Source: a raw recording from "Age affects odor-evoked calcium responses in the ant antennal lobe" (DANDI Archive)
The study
The authors image calcium in the antennal lobe of living clonal raider ants (Ooceraea biroi) aged about two weeks (nurse-like) or two months (forager-like), giving five general odorants and two alarm pheromones at 3% or 48% in paraffin oil, to ask whether odour coding differs with age.

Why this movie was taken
It is one of many recordings in that collection, not chosen for what it shows. A 15-day-old worker is given 3% isopropanol, triggered from 2.4 to 7.4 s. GCaMP6s (brighter when calcium rises) is in Orco-positive olfactory sensory neurons, whose axons end in the glomeruli. Two-photon, right antennal lobe; up is lateral, right is anterior (the picture may be rotated or mirrored). Top row: mean of 4 planes 25-70 µm deep; bottom row: 4 planes 85-130 µm deep; glomeruli outside these are missed. Left: fluorescence, contrast set separately for each row. Right: change from the mean of the first 3 volumes (dark grey none, brighter a rise, black a fall). 40 volumes, 1.21 s apart, 0 to 47.18 s; 0.385 µm per pixel. Planes were aligned in x and y only: depth shifts can cause flicker or mottling, and bleaching slow dimming.

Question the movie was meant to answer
Does calcium in the antennal lobe change around the isopropanol presentation, and if so where, when and for how long?

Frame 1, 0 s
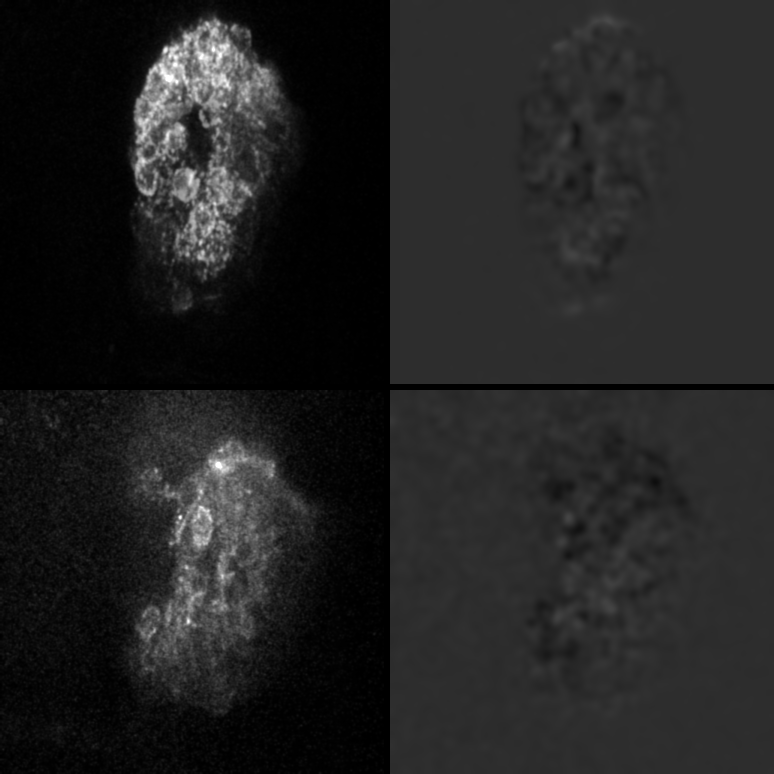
The antennal lobe is the ant's first olfactory relay. Orco-positive sensory neurons have their cell bodies in the antenna and send axons into the lobe, where they end in glomeruli on projection neurons and local interneurons. From other work, neurons that express the same odorant receptor generally converge on the same glomerulus, and this ant has roughly 500 of them. An odorant opens receptor-Orco channels in the antenna, spikes travel down the axons, and calcium enters the terminals. GCaMP6s therefore reports sensory input to each glomerulus, not the output of the lobe. The test is whether 3% isopropanol, a general odorant, recruits particular glomeruli in this young worker, and for how long.

No odour has been given yet, so the lobe is at rest. Resting GCaMP6s already shows the anatomy: sensory terminals pack the shallow planes, with some glomeruli outlined as rings, probably because the axons end mostly at the glomerular rim. The dark gap among them probably holds few Orco axons. Deeper terminals look dimmer and more diffuse, partly because light scatters in tissue. The change maps show only fine, mixed mottling and no glomerulus-sized rise. Because this volume helps set the baseline, that is expected and cannot rule out steady spontaneous firing.

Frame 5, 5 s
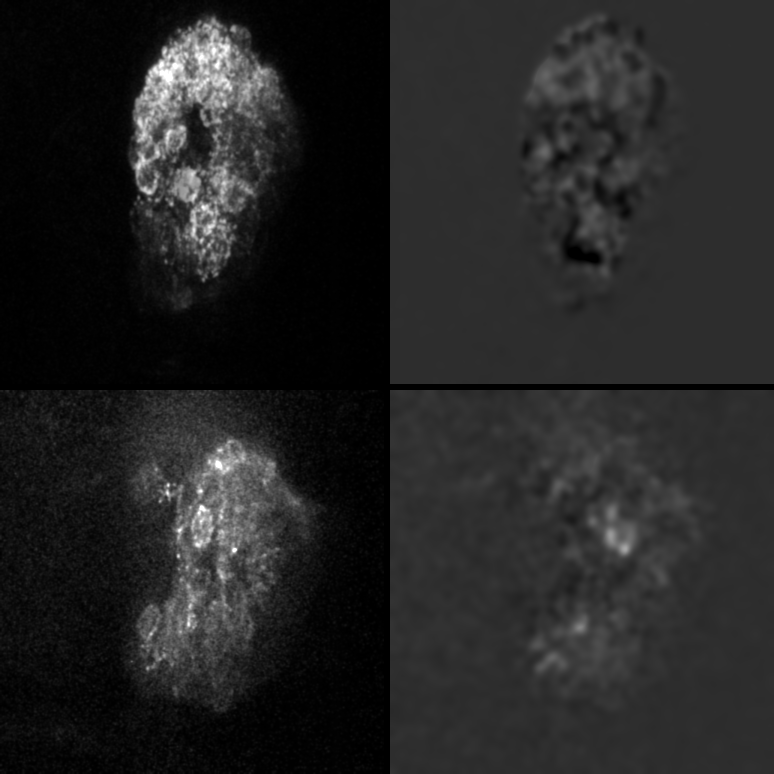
Two groups of sensory terminals are probably starting to respond to isopropanol. In the deep planes, calcium stays near baseline through 2.4 s, is barely raised at 3.6 s, and by 4.8 s has risen about 40% in a compact, patchy cluster midway along the lobe's posterior-anterior axis, in its lateral half, consistent with one or a few neighbouring glomeruli. In the shallow planes, terminals across the lateral part of the lobe, most clearly on its posterior side, rise about 20% in the same volume. A delay of about 1 to 2.5 s after the trigger probably combines odour travel to the antenna with GCaMP6s's slow rise.

Weaker rises near the medial-posterior edge of the deep planes are less certain, because the resting glomerular outlines there have also changed, as if the tissue moved in depth. Movement also best explains the dark shallow medial patch: it is already appearing at 2.4 s, around the trigger, and deepens as a different glomerular outline comes into view. It is therefore not good evidence of inhibition. Both lateral rises appear after that shift has developed, which favours a real response, but their time course must be checked.

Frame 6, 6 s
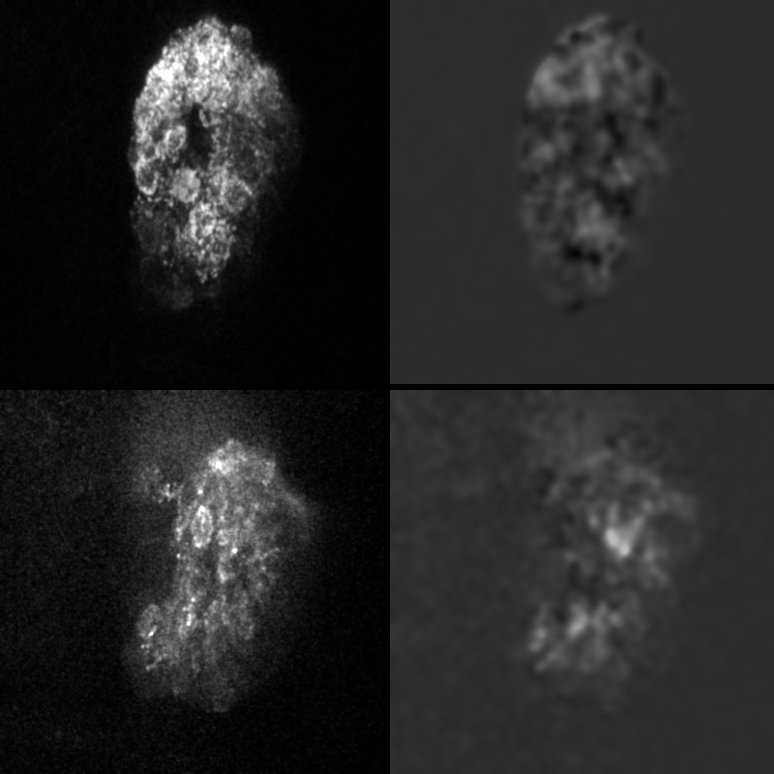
Sensory input is probably strongest now in the shallow lateral terminals, while isopropanol is still on. Their calcium climbs from about 20% to 35% above baseline in one volume, in a broad posterior-lateral patch and a second patch beside it, each wide enough to hold several glomeruli. The glomerular pattern there is nearly the same as one volume earlier, so movement is a poor explanation for this step. Several receptor types may be recruited together, as a general odorant would do. The granular terminals in the shallow medial part also rise, but a new ring-shaped outline appears among them, so that rise is less secure.

The deep lateral cluster stays raised in the same place and brightens further, from about 45% to 70%, which makes a single-volume flicker unlikely. Its strongest signal follows part of a curved outline, consistent with terminals at a glomerular rim, although a rim brought into focus would look similar. The deep medial group has grown from a few small spots into several patches, but oval outlines are also becoming clearer there, so movement in depth probably contributes. The dark shallow medial patch has shrunk while odour is still on, which further favours movement over sustained inhibition.

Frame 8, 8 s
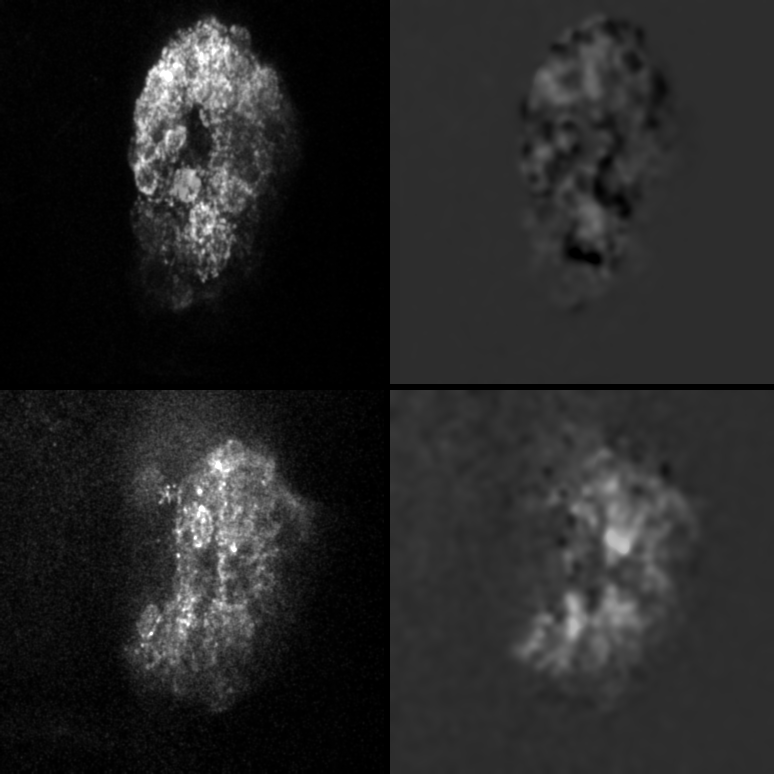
Sensory input is starting to separate into two time courses about 1 s after the odour command ended at 7.4 s. The shallow lateral terminals hold about 30-35% above baseline at 7.3 s and have dropped to about 20-25% by 8.5 s, so they rise and begin to fall close to the odour's own timing, as expected if their receptors are activated only while isopropanol is present. Dark patches deepen among the shallow glomeruli by 8.5 s, so a little of this fall may be movement.

The deep lateral cluster does the opposite. It holds at about 70% at 7.3 s and fills in to a compact, brighter spot near 90% by 8.5 s, with a weaker rise extending laterally. Residual isopropanol at the antenna, continued firing and slow GCaMP6s decay could all outlast the command. The deep medial terminals also strengthen and broaden toward the anterior; their rise at 7.3 s is the cleaner evidence, because the shallow planes barely shifted then, making recruitment of several deep glomeruli more likely. By 8.5 s the deep outlines have shifted again, so movement may inflate part of the later spread.

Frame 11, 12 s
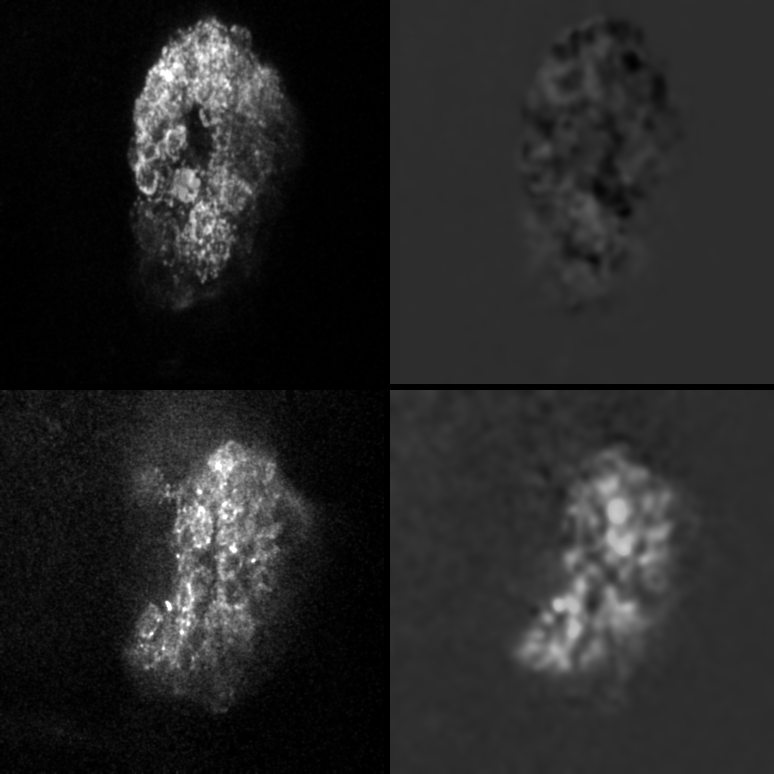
The deep terminals reach their brightest while the shallow response fades, nearly 5 s after the odour command ended. The shallow lateral terminals have fallen to about 10% above baseline by 12.1 s, so their response probably lasted only a few seconds beyond the odour. The deep lateral cluster roughly doubles its resting signal by 10.9 s and eases slightly by 12.1 s. Just lateral to it, a weaker rise present since odour sharpens between 9.7 and 10.9 s into a round spot, where a small glomerular outline also comes into view in the fluorescence, while bright beads appear near the medial-posterior edge.

New anatomy at several sites at once means that movement in depth probably adds to this late deep rise. Lingering odour or prolonged firing could also sustain calcium, since GCaMP6s decay alone would probably have begun to lower the signal. In fruit flies, some odour responses in Orco-positive axons outlast the stimulus (PMC5960692). The beads are hard to separate from movement, but the smoother rise across the deep medial-anterior terminals began during odour and levels off here, which fits input better.

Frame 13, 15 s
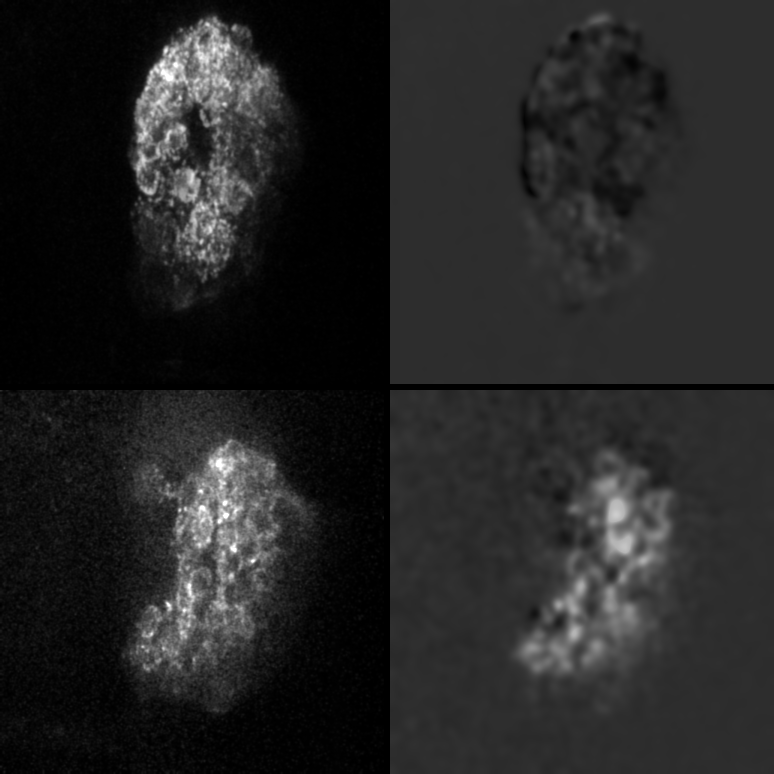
The deep terminals are beginning to lose part of their raised signal about 7 s after the odour command ended, and the shallow lateral terminals are back near baseline. The original deep cluster, now cup-shaped, has fallen from about twice its resting level to about 85% above it; the round spot beside it peaks near 105% at 13.3 s and is only slightly lower at 14.5 s. The weaker rise across the medial and anterior terminals thins. Calcium cleared as input wanes would do this.

Movement still adds to it. The medial-posterior beads give way to a mix of bright and dark spots, as expected if terminals move out of focus. At 14.5 s a thin dark band appears along the lobe's posterior edge while the dark shallow medial patch vanishes, which is the tissue shifting, briefly toward its starting arrangement, rather than inhibition switching on and off. The lateral pair stays bright through that return, mildly favouring sustained calcium. Such slow decay would need lingering isopropanol or continued firing, so the response's duration is not yet clear.

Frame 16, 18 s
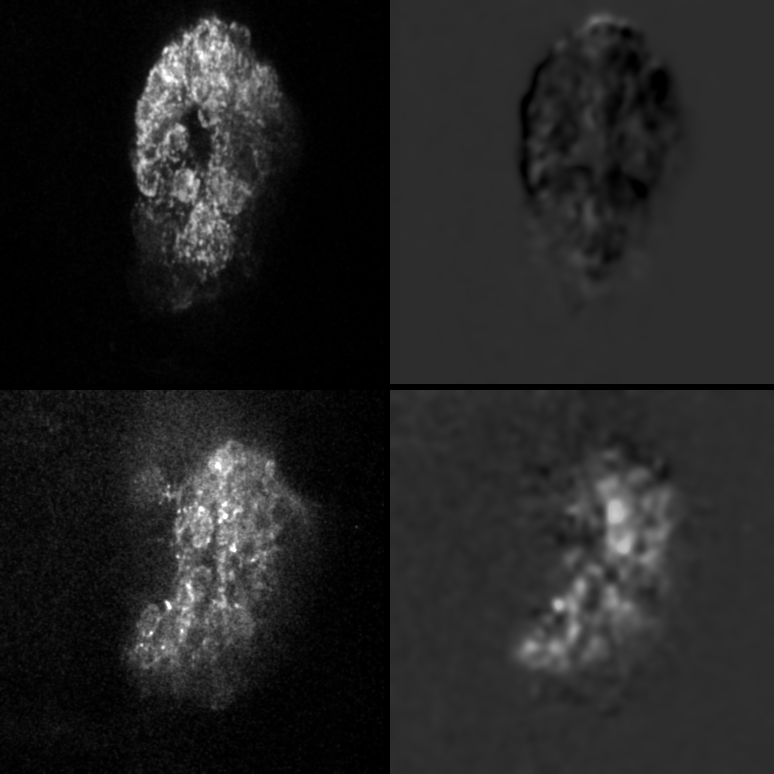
The deep lateral cluster and the round spot beside it stay raised to 18.2 s, about 11 s after the odour command ended, while the tissue around them moves back and forth. At 15.7 and 16.9 s the shallow terminals break into coarse bright and dark patches and the weaker deep rise broadens again. By 18.2 s the dark band returns along the posterior edge and the deep rise thins. The same pairing at 14.5 s means that the thinning then was partly movement.

This movement offers a test. At 18.2 s the shallow medial dark patch is gone and the shallow glomeruli again resemble their starting arrangement, though dimmer, yet the original cluster is still nearly 80% above baseline and the round spot about 100%. If a lasting change in depth had made the pair bright, it would be expected to fade sharply when the lobe returned, unless the deep tissue did not follow. That favours sustained calcium in these terminals, from prolonged firing or lingering isopropanol. The medial patches change more with the movement and remain weaker evidence of odour input. The shallow lateral terminals stay near baseline, so their response is over.

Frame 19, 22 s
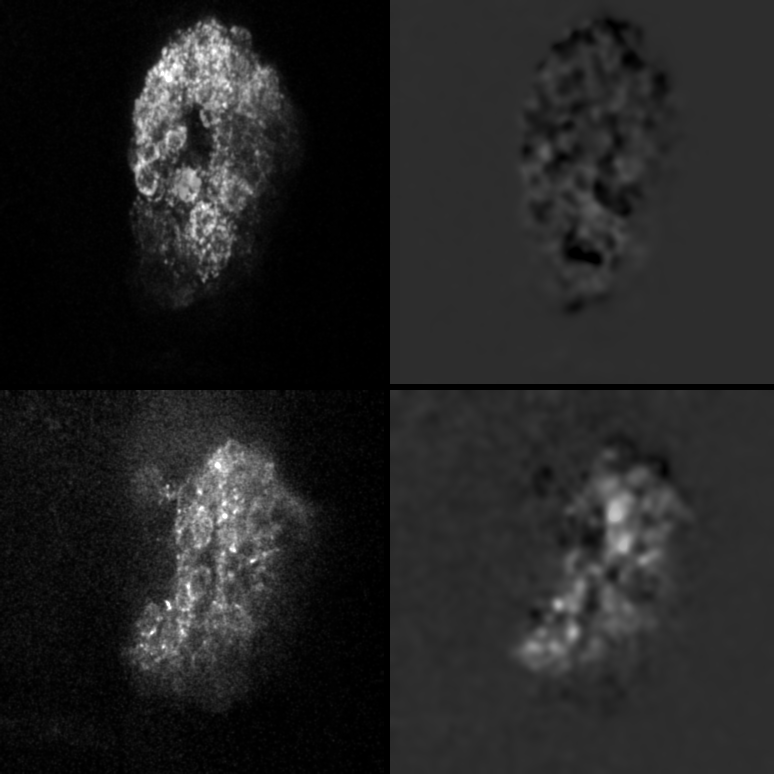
The deep lateral terminals are slowly losing calcium signal by 21.8 s, more than 14 s after the odour command ended. The original cluster is now just under 70% above baseline, about a third below its peak, and the round spot has eased from about 105% to 85%. GCaMP6s decay alone would be too fast for this, leaving waning sensory firing, lingering isopropanol or a change in depth. The decline is gradual and continues through several shifts of the lobe, which fits a long, weakening input better than a single jump to another depth.

The shallow terminals show what movement does. Their dark posterior band disappears by 19.4 s, and a sharp dark patch appears near the medial end, weakens at 20.6 s and returns at 21.8 s as a ring-shaped glomerular outline becomes clearer there. Inhibition of sensory input is unlikely to switch that way. The deep medial-posterior patches persist with small rearrangements and remain weak evidence of odour input.

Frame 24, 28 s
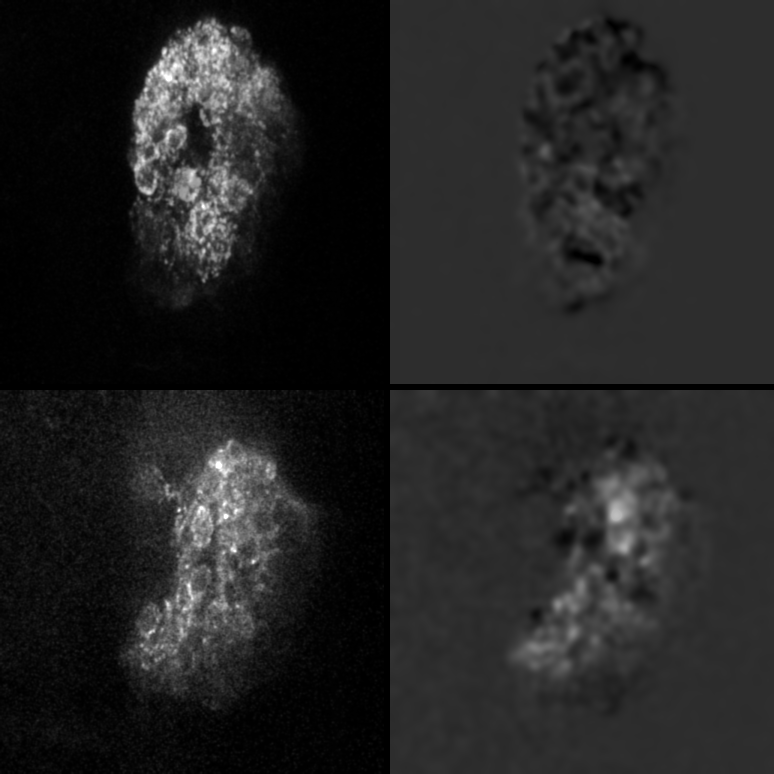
The deep lateral terminals continue to decline toward baseline but are still clearly raised at 27.8 s, about 20 s after the odour command ended. The original cluster has fallen to about 55% above its resting level, roughly half its peak, and the round spot to about 75%. The deep medial-anterior terminals have lost more, from about 70% at their peak to about 25-30%, while the medial-posterior beads hold with rearrangements. Neighbouring groups may therefore recover at different rates, though uneven movement could contribute.

The shallow terminals offer another partial test. Their dark medial patch nearly vanishes by 26.6 s as the mottling fades, then returns at 27.8 s. Around 26.6 s the shallow tissue was probably closest to its starting depth in this interval, yet the deep lateral pair stayed bright. That favours sustained calcium, from lingering isopropanol or continued firing. It is not decisive, because fixed dark spots beside the deep cluster persist too, suggesting that some deep tissue remained displaced.

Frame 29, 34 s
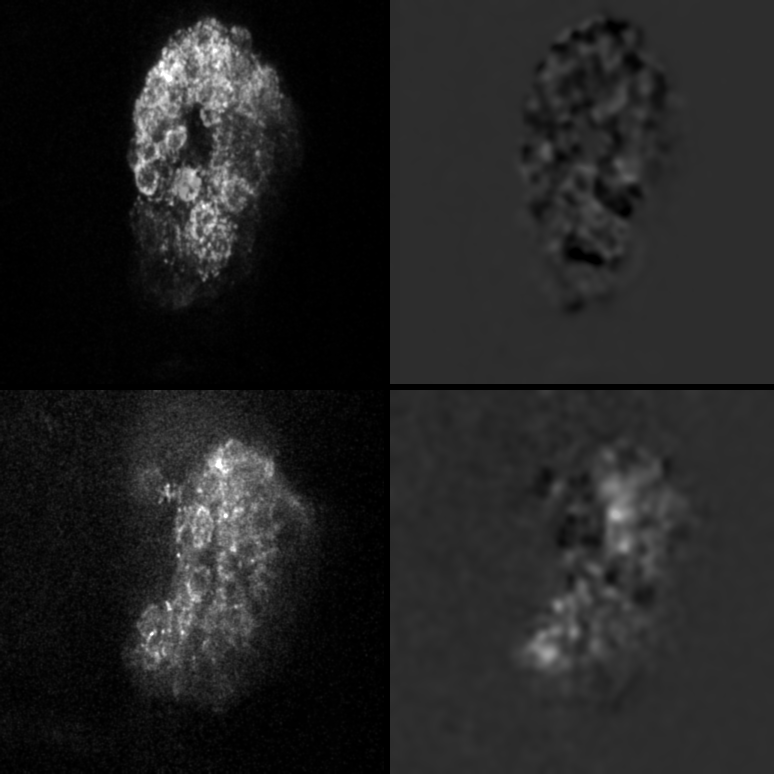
The deep lateral terminals keep recovering slowly to 33.9 s, about 26 s after the odour command ended. The original cluster falls, with small fluctuations, from about 55% to 40% above baseline and the round spot from about 75% to 65%, while the deep medial-anterior terminals are nearly back to baseline. A brief pulse of input would normally fade faster as odour clears and calcium is pumped out, so a decline this long needs isopropanol lingering at the antenna or receptors, firing that outlasts it, or a slow drift in depth. Its smoothness fits either waning input or slow drift; bleaching may add a little.

The tissue around the pair keeps moving. At 30.2 s the shallow mottling sharpens across the whole lobe, then weakens and partly returns, with the same dark patches as before. The deep medial beads gather into a brighter spot near the posterior edge; with odour long off and the other deep terminals fading, this is more likely movement than new input.

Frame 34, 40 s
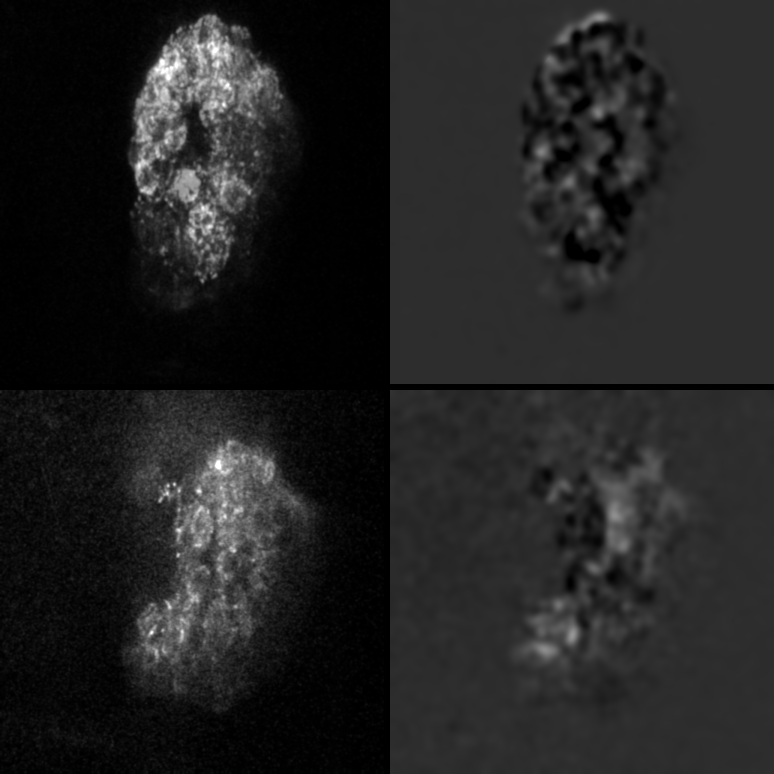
The deep lateral terminals continue their slow loss of signal, about 30 s after the odour command ended. The original cluster falls from about 40% above baseline to 25% and the round spot from about 65% to just under 50%, leaving a flatter, duller column by 39.9 s. The deep medial-anterior terminals have returned to baseline. Calcium clearance as lingering input fades could produce this.

The lobe also shifts. Over the same volumes the shallow glomerular rings at the posterior edge blur, the dark gap between glomeruli narrows, and coarse dark patches spread through the whole shallow lobe. Such a broad change points to a new depth shift rather than inhibition of many receptor types. The deep pair shows no matching step: its decline runs on at about the earlier pace and the deep anatomy changes only gradually. The shift therefore probably did not cause most of the fading, though it may add to it. The deep medial-posterior spot breaks into several patches and still gives no clean sign of input or recovery.

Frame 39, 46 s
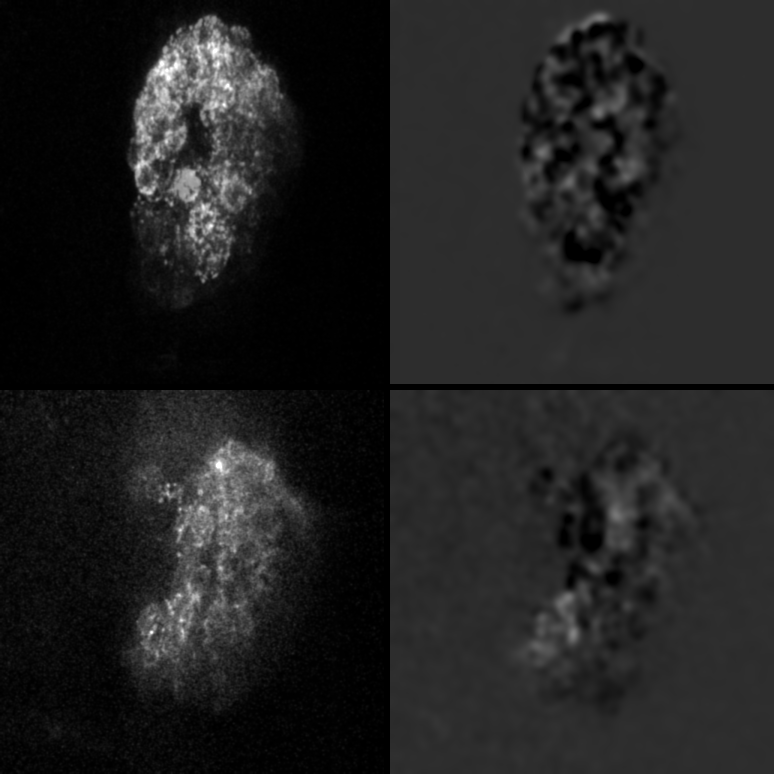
The deep lateral terminals are close to the end of their decline, about 39 s after the odour command ended. Their column fades gradually between 41 and 46 s, the original cluster to about 10% above baseline and the round spot to about 35%. This looks like the tail of the slow recovery that began after about 11-13 s, although a slow drift in depth and bleaching could add to it.

Movement is clear beside it. Just posterior to the column, scattered dark spots merge into two sharp patches below baseline, while the oval glomerular outline there blurs in the fluorescence. One glomerulus leaving focus explains this more easily than sensory inhibition starting so late. The deep medial-posterior patches also dim and rearrange, and the shallow terminals keep their coarse dark patches, so the lobe has probably settled at a different depth.

Near the end of the recording, the deep lateral rise that began during odour therefore remains a probable response. Its onset and gradual decline are orderly, but how much of the tail is calcium cannot be settled here.

